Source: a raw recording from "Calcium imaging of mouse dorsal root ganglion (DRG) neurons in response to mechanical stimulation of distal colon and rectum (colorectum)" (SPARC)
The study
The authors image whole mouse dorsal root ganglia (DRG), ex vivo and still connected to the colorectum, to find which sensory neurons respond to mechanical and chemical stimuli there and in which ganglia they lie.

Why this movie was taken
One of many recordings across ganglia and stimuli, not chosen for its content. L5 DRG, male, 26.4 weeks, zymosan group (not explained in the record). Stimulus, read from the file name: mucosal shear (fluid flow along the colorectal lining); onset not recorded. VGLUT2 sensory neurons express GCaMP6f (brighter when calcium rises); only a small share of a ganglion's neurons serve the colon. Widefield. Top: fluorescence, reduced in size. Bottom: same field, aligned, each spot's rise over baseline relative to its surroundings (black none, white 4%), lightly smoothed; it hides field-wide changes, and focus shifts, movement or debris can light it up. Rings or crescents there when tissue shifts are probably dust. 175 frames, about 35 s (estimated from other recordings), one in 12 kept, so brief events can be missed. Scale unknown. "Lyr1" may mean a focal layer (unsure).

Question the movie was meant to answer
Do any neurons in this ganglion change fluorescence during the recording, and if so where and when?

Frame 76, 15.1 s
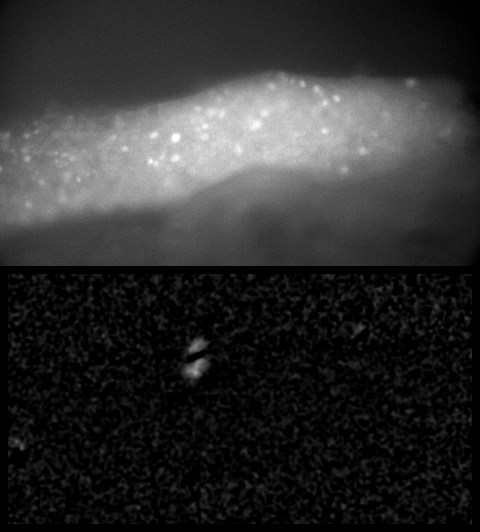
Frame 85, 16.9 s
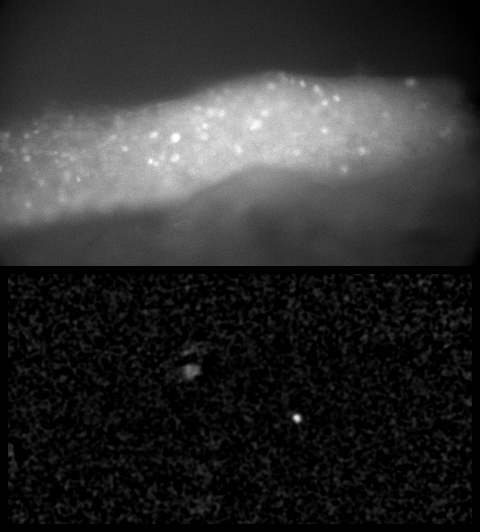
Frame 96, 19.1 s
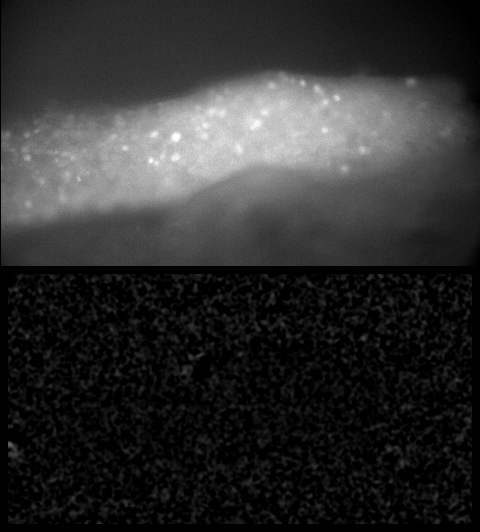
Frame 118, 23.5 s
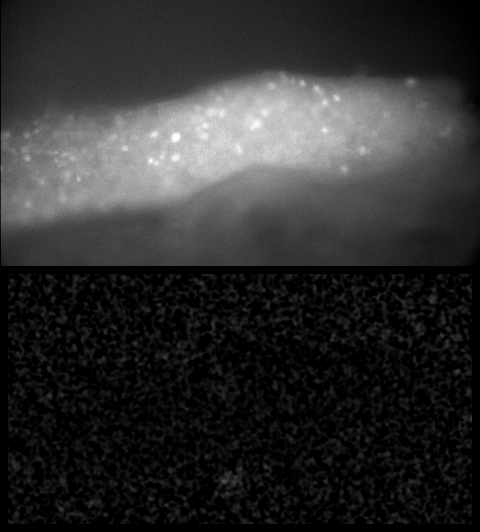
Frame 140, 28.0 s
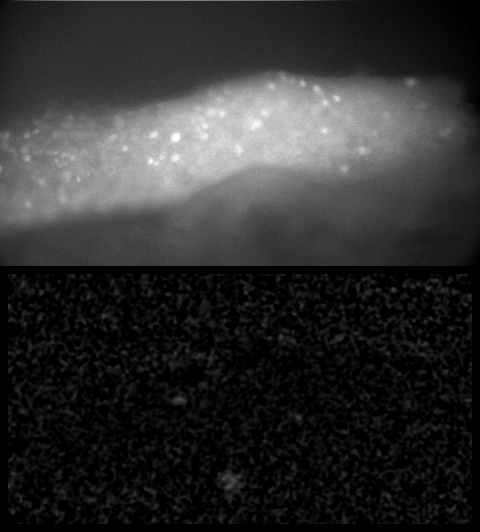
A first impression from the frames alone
One neuron, barely visible at rest, gives three brief calcium responses with irregular spacing. Seen: a compact round spot peaks near 16.9, 26.1 and 28.2 s at one fixed place, at about 5.5, 3 and 4% above its surroundings by the earlier notes. It has no loss beside it, and each rise fades in place within about 0.8 s. A faint spot is already at this site at 28.0 s, so the third rise began by then. Established: spikes invading a DRG soma raise GCaMP6f quickly, and it recovers in about a second. Inference: this is one or a few spikes per event. With intervals of about 9 and then 2 s and no known stimulus onset, shear, spontaneous firing and injury discharge all remain possible. The earlier notes place activity at the same site in another shear recording and in one of two distension recordings. The cell is dim at rest, so choosing cells by resting brightness would miss it.

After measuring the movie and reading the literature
One sensory neuron fires at unpredictable moments
In a mouse spinal sensory ganglion still wired to the gut, one ordinary-looking nerve cell flashed briefly three times; in three other recordings it flashed once, six times and not at all, so the flashes are real but nothing here shows that the gut stimulus caused them.

The cause of this cell's firing cannot be tested here: there is no valve log, no unstimulated recording and no electrical recording. What can be tested is whether the flashes are real, and they are. One soma-sized spot inside the L5 ganglion brightened three times, at 16.9, 26.1 and 28.2 s, by 5.1, 2.9 and 3.9% over a surrounding ring, against noise of 0.38%. It is in the fluorescence panel as well as the processed one. Fitting out image shift, brightness and defocus left nearly all of every rise, at least 6.0 grey levels where control sites never exceeded 1.42, and no paired loss. Two facts cut the other way without changing this: the ring also rose by about 0.5%, and the third event came with a small image shift.

The cell is not specially dim. A resting spot lies beneath the events, and only 31% of 93 resting spots are brighter. The authors' published detection uses variance, not resting brightness.

The site was active in three of four L5 recordings of this animal: three runs here, one in the other shear recording, six in one distension recording and none in the other, where added events of the smallest size were found 160 times in 160.

I infer one or a few spikes per rise. Intracellular recording by the same group ties such transients to single spikes (PMC6513768), and the nearest paper reports sparse, singly resolved spikes during shear (PMC7991386). Against this, our widths of 0.5-0.8 s are shorter than its 1.31 s, and the second rise is just under its 3% criterion. Keeping one frame in 12 limits widths and spike counts, though it could not create the spot.

Is the firing driven by the gut? Dust movement shows two 5-s plateaus at the same frames in both distension recordings, consistent with pressure steps. The cell ignored them in one recording. In the other, three of six onsets fell within them (P = 0.21), and the strongest firing began about 2.6 s after the last ended. Shear events shared no common time. That speaks against reliable driving. But none of ten runs came before the first detected motion, which speaks against purely ongoing firing (nominal P about 0.04, post hoc, runs not independent). I hold the two explanations about even.

As biology this is ordinary: sparse spikes are the published use of this preparation, and irregular spontaneous transients are known from inflamed mice (PMC11017743). What remains is a caution from one cell in one animal: a single run may not classify a neuron reliably.

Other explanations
1) Gut-driven but unreliable afferent, about 50%. For: active in 2 of 2 shear recordings; 0 of 10 runs precede the first detected motion, which is 189 of 700 frames (nominal P = 0.04, or 0.05 without the silent movie; post hoc, loosely defined motion onset, runs not independent). Against: 0 runs in one distension recording with the same plateaus; the two largest runs (166-170, 172-175+) begin about 2.6 s after the last plateau; shear times differ (85, 131, 141 versus 52).
2) Ongoing, ectopic or injury discharge, with or without a zymosan effect, about 50% together, not separable. For: irregular, low-rate, no locking shown. Against: the quiet early parts of all four movies (above). Test needed: an unstimulated recording; none is available. Whether this cell innervates the colon is untested.
3) Dust, particle, motion or focus, below 3%. For: event 3 coincides with a small shift. Against: the motion, brightness and defocus fit leaves at least 6.0 grey levels in each event against a control maximum of 1.42; fixed position across 3 movies; large motion in Lyr1 distension lit no spot here.
4) Missed activity through focal layer, below 10%, for the silent movie: main and Lyr1 distension have equal sharpness (3.58) and nearly equal resting ratio (1.056, 1.052).
5) Glial or neighbouring-cell calcium: unlikely, since expression is VGLUT2-driven (record) and the rises last under 1 s (inference).

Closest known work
PMC7991386 (opened): nearest. Same kind of preparation, indicator and stimuli; sparse shear-evoked single-spike transients. Left as new: only that this one cell was inconsistent between runs, in one animal.
PMC6513768 (opened in passages): concurrent intracellular recording ties GCaMP6f transients to single spikes. Differs: only 7 of 791 colorectal neurons were in L5, all high-threshold muscular, so a shear-active L5 cell does not fit that earlier sample, which counts somewhat against a colonic origin.
PMC11017743 (opened in passages): irregular spontaneous calcium transients in L4 DRG in vivo during inflammation, silenced by nerve lidocaine, below 1 Hz. Differs: GCaMP6s, in vivo, paw or joint inflammation.
PMC6529466 (abstract only, not opened): acute nerve transection induces spontaneous activity in the adjacent uninjured DRG.

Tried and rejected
Motion, brightness and focus as the cause: rejected by regression and control sites. Could projection or excerpting produce it? The bottom panel is a processed projection, but the rises are also in the deposited fluorescence, as measured in the top panel, which is reduced in size and apparently already aligned (black edges); alignment error was tested. Keeping one frame in 12 cannot create a soma-sized spot lasting 3-4 consecutive kept frames, but it can hide spikes, lower peaks and shorten or distort widths and counts. Dating shear onset from motion: tried, ambiguous (frames about 42-50 in main, 32-48 in the other shear movie). Lyr1 and Lyr2 shear as simultaneous cameras: rejected, the cell fires at different frames. Dim-cell claim: weakened. Detection failure in the silent movie: rejected, 160/160. My first draft said eight of nine positions lay within 1.5 px, called the ring flat and leaned 60:40 to ongoing firing; a check corrected all three. Literature searches for zymosan work by this group and colon-neuron variability gave nothing closer.

